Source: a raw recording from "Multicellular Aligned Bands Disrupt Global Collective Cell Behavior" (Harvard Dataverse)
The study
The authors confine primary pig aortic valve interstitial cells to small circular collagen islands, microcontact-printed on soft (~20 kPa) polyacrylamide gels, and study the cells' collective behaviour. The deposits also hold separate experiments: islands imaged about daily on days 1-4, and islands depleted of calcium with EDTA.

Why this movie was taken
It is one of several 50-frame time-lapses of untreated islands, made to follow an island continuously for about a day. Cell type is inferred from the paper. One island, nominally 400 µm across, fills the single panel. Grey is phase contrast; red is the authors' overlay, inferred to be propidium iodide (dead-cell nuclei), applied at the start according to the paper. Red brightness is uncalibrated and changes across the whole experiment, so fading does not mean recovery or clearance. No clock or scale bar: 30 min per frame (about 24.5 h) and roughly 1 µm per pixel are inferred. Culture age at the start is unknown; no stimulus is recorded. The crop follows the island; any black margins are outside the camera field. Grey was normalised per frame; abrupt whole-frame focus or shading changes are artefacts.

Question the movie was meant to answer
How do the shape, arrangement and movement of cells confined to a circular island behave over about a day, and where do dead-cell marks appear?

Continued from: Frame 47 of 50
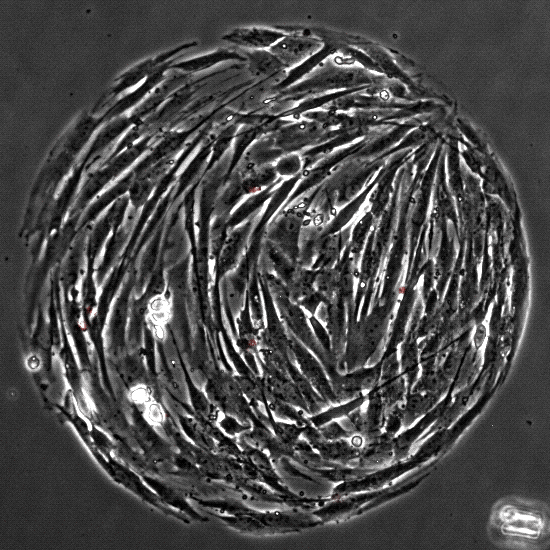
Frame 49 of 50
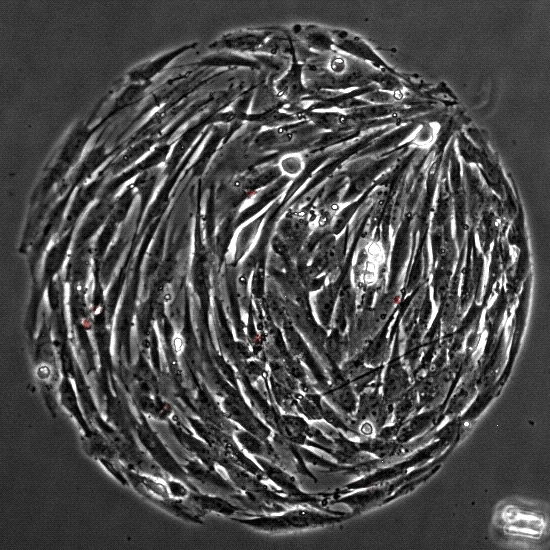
The sheet ends the day as it spent it, dividing within streams that hold. At the lower-left rim a sphere appears within 30 min and by 60 has become two flattening bodies in line along the boundary, a probable division in under an hour. The left lobed stack stretches along its stream in the first 30 min and is lost among spindles in the second, leaving a small bright remnant; the pair below it flattens sooner. The last 30 min bring a new doublet right of centre, stacked along the fan of cells, and a swelling cell where that fan converges.

The upper-interior smooth round body persists all hour without splitting, so delayed mitosis or weak attachment are both possible. Near the top rim a spindle retracts into a branched cell, showing that reorientation can happen without division.

The bottom propidium iodide mark rides another 25 µm along the rim. About seven marks remain, with no clear new death.

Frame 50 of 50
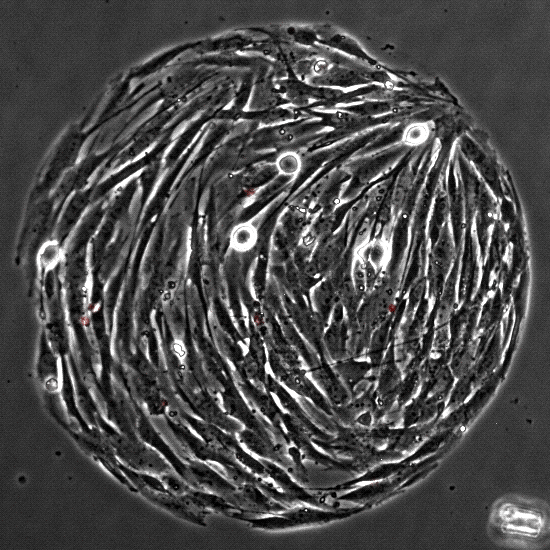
The sheet is still dividing at the last frame, and its streams remain intact. Right of centre, the doublet loosens within 30 min into flattening bodies, one still rimmed by bright contrast, consistent with daughters respreading. The pair at the lower-left rim is lost in its band. Meanwhile, the swelling cell where the fan converges becomes an oval sphere, a swollen spindle in the upper interior pulls into a full sphere, and a left-rim cell rounds; all three are probably entering mitosis. The smooth round body above still does not split. In the lower interior, a small round body gives way to a dark triangular one, probably a cell reattaching.

Two inner propidium iodide marks shift about 7 and 14 µm in opposite directions, so local transport still differs across the island. About seven marks are readable, with no clear new death. Over the day, individual cells rounded, moved and respread, while the rim stayed circumferential and the left-hand streams largely persisted; alignment at upper right changed most.

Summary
Valve interstitial cells held a crowded, ordered sheet on the collagen disc for about 24.5 h while individual cells kept changing shape and place. Adhesion to collagen, neighbour contact and bare surrounding gel probably maintain the order: rim cells lay along the boundary and interior cells formed curved streams. Throughout, cells rounded, often became doublets and respread within 30–60 min. Most were probably dividing, though DNA was unlabelled. Two cells behaved differently. One, round by 2 h, never respread and turned granular around a propidium iodide mark at 16 h. Another, compact from 11.5 h, collapsed at 22.5 h without a mark. Interior patches, probably exposed collagen, opened at 16.5–17.5 h and closed by 19 h. The outermost cells drifted slowly around the boundary in one sense while the centre did not turn.

Distances take the island as its nominal 400 µm across; at 1 µm per pixel they would be about 30% larger.

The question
Mostly answered for shape and movement, partly for death. Cells stayed spindle-shaped and aligned, circumferential at the rim and in streams inside, with broad, flat cells near mismatches. The left-hand streams changed little and the upper-right ones most. Interior movement was local and often reversed. Along the outermost rim, cells drifted counterclockwise (left side toward the bottom, top toward the left) in almost every frame, roughly 20–40° over the day, with much less inward and none near the centre. Individual cells departed from it: one lower-left mark advanced, reversed (frames 8–20), then rode the rim about 170 µm at 20 µm/h (33–50), while the left-hand pair barely moved. In two other untreated islands the rim showed little net drift, so this is not a general rule. About seven marks began mainly at the left and lower-left periphery, with two farther inside. The one clear new death was interior (32–33). Changing stain brightness, focus shifts, uncertain identities and unreadable stain in frames 21–25 limit death counts. One island cannot establish a spatial rule.

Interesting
1. Two mismatches recur: a fan at upper right, which moves between the rim (frames 16–28, 50) and the interior (36–41), and a wedge in the lower interior throughout. Two half-turn defects are what spindle cells in discs show elsewhere [PMC8767198]. They could concentrate contractile stress. I am confident of the geometry, unsure of the stress. Test: map orientation and traction in many islands, with and without blebbistatin.

2. One cell stayed round for about 14 h before apparent membrane failure, and a second for about 11 h before collapsing. This could be detachment-induced death or failed mitosis. I am fairly sure of the sequences, though tracking has 30 min gaps; the cause is unknown. Test: image chromatin and caspase reporters, then restore adhesion or inhibit caspases.

3. Many probable daughters separated along their stream, and one cell divided between beaded strands (26–28), but three doublets lay across the stream or the cell's former axis (28, 30, 31). Retraction fibres, which guide spindles and respreading in other cells [PMC7614879], may bias division without dictating it. Confidence is moderate to low. Test: label DNA and spindles, measure division angles at shorter intervals, and cut fibres by laser.

4. The one-way rim drift could be chiral edge flow or a chance bias. The direction is firm, the angle approximate. Test: measure its sense in many islands.

